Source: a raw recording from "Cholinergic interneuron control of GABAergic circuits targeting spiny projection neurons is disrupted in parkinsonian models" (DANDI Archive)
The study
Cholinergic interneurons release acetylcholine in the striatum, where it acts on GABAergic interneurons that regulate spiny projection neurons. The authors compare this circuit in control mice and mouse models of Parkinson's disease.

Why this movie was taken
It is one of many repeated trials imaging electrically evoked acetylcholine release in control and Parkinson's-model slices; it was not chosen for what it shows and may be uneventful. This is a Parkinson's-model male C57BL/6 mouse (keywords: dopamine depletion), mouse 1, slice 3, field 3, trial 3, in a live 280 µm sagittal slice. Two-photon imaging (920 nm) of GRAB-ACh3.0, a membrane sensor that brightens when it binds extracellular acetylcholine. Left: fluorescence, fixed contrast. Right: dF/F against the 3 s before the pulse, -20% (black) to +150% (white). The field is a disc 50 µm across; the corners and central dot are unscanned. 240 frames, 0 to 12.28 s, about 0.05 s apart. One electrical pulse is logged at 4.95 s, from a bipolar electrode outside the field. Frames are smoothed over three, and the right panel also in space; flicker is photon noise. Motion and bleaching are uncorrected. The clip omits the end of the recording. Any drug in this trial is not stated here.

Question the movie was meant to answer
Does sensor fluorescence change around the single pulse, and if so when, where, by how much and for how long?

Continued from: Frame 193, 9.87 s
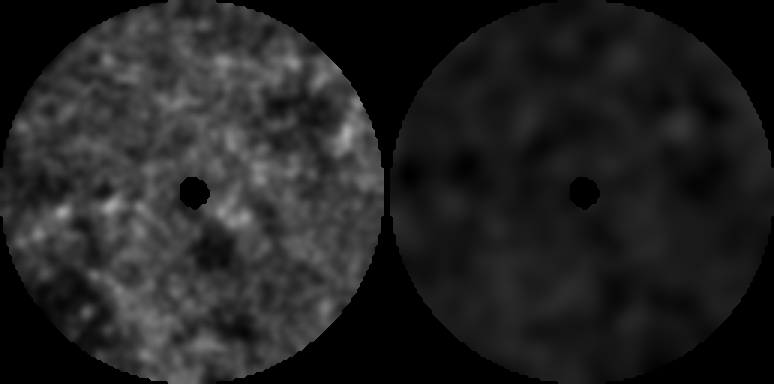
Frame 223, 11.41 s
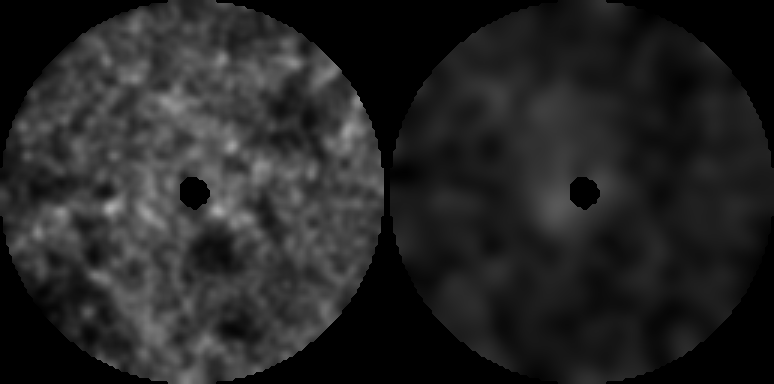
A local, spontaneous release of acetylcholine has probably begun just left of the centre, about 6.4 s after the pulse and with no further stimulus logged. Extracellular acetylcholine stayed near rest through about 11.3 s. A small patch beside the centre first brightens at 11.36 s, and by 11.41 s dF/F there is about 25-30%, with roughly 15% in a band of neuropil extending about 15 µm above it, while most of the field stays near zero. This patch is broader and stronger than the earlier flicker, and it lies in sensor-rich neuropil whose neighbouring gaps hold still, so drift or a sparse-sensor ratio is unlikely.

One spontaneously firing cholinergic interneuron, or a few of its axon branches, could supply such a patch, with acetylcholine spreading among neighbouring processes; in other striatal slices, firing a single cholinergic interneuron gave acetylcholine signals this sensor could detect (PMC10611775). The evoked rise also appeared first centrally, apparently through scan order, so this could be the start of a wider event, although its lopsided shape favours local release. These first samples cannot settle this; sensor-paced decay over several hundred milliseconds would support release over noise.

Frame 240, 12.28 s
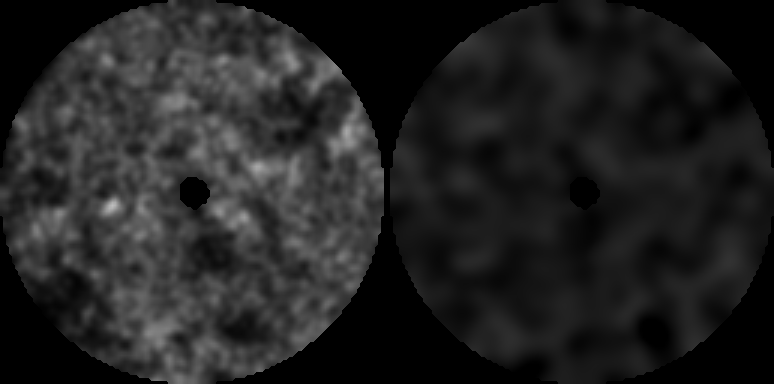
The local rise in acetylcholine has probably come from spontaneous release by one or a few cholinergic axon branches, because the sensor signal grew, persisted and then decayed in place. At its height, at 11.46-11.51 s, it stood about 20-30% above the preceding level and covered nearly a fifth of the field, as a band running from beside the centre out to the upper-left rim. Beside the centre dF/F was still about 20-25% at 11.56 s, fell to a few percent by 11.71 s and was close to its earlier level by about 11.9 s. The samples at 11.41 and 11.56 s share no scans through the smoothing, so independent noise is unlikely to explain both. A decay time constant of about 0.2 s fits transmitter leaving GRAB-ACh3.0, much as after the pulse.

The rim joined in on that one side only, a sample or so after the centre, which scan order largely explains without a travelling wave. Unlike the pulse, which recruited axons across the field, this event left most neuropil at rest. It shows that some axons can probably still release acetylcholine unprompted, but one event cannot reveal an effect of dopamine depletion.

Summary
Cholinergic interneuron axons mesh through the striatal neuropil and release acetylcholine, which GRAB-ACh3.0 reports where it reaches sensor-bearing membrane. Acetylcholinesterase is known to clear the transmitter, and inhibiting it prolongs this sensor's signal in other striatal slices (PMC13449880), so the decay reflects release, clearance and the sensor's own unbinding. Before the pulse, no release stood out from noise; only a slow dimming, probably bleaching, was shared. The pulse at 4.95 s evoked a field-wide rise, probably by driving many axon sites together; its apparent start at 4.88 s comes from smoothing. The sensor peaked near 5.0-5.04 s, then dimmed with an initial time constant of roughly a quarter second. Central neuropil fell below half its peak by 5.24 s. From about 5.5 s the decay slowed into a small tail, about 7% at 6.06 s and gone by roughly 7 s. The centre led both rise and fall, which scan order explains better than a spreading wave. No rebound or pause was resolved. From 11.36 s a smaller, local rise appeared beside the centre, reached the upper-left rim, peaked near 11.46 s and faded by about 11.9 s, probably spontaneous release.

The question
Yes: sensor fluorescence changed clearly around the pulse. dF/F rose across almost the whole field, to about 90% in both central neuropil and rim, within roughly 0.1 s of stimulation. It was about half gone 0.25-0.3 s after the pulse and within about 7% of rest by 1.1 s. The frames at 4.93, 5.04, 5.19 and 6.06 s show this best. For this trial the answer is clear on occurrence, extent and approximate size and duration. It is only partial on exact onset, peak and fine spatial pattern, because of smoothing, scan order and noise. One trial, with drug state unstated, cannot show an effect of dopamine depletion.

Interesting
1. Local release about 6.4 s after the pulse: one or a few cholinergic branches may have fired spontaneously, raising the sensor by 20-30% over nearly a fifth of the field. Fairly sure it is not noise, because it persisted across independent samples and decayed with a time constant of about 0.2 s, but it occurred once. Longer unstimulated recordings, with tetrodotoxin and an acetylcholine-insensitive sensor, would test this.

2. Micrometre-scale weak spots: the one right of centre reached only about 35% at the peak. It and a second one left of centre lie on structures that were among the brightest at rest, so light that does not respond to acetylcholine probably dilutes the ratio. The absolute rise right of centre was also smaller than the field median, so sparse responsive membrane or sparse release may contribute. The structure loses contrast only because its surroundings brighten, so a focal shift is not needed. Averaged trials, a reference dye and saturating acetylcholine would separate these.

3. Slow tail and late dimming: a tail of several percent outlasted the fast decay by about a second, from lingering acetylcholine, asynchronous release or slow sensor. From about 8 s the neuropil sits 2-4% below baseline. Bleaching is likeliest, since the signal was already dimming before the pulse; a fall in tonic acetylcholine is a weaker possibility. No-pulse trials and a muscarinic antagonist, which blocks this sensor, would distinguish them.

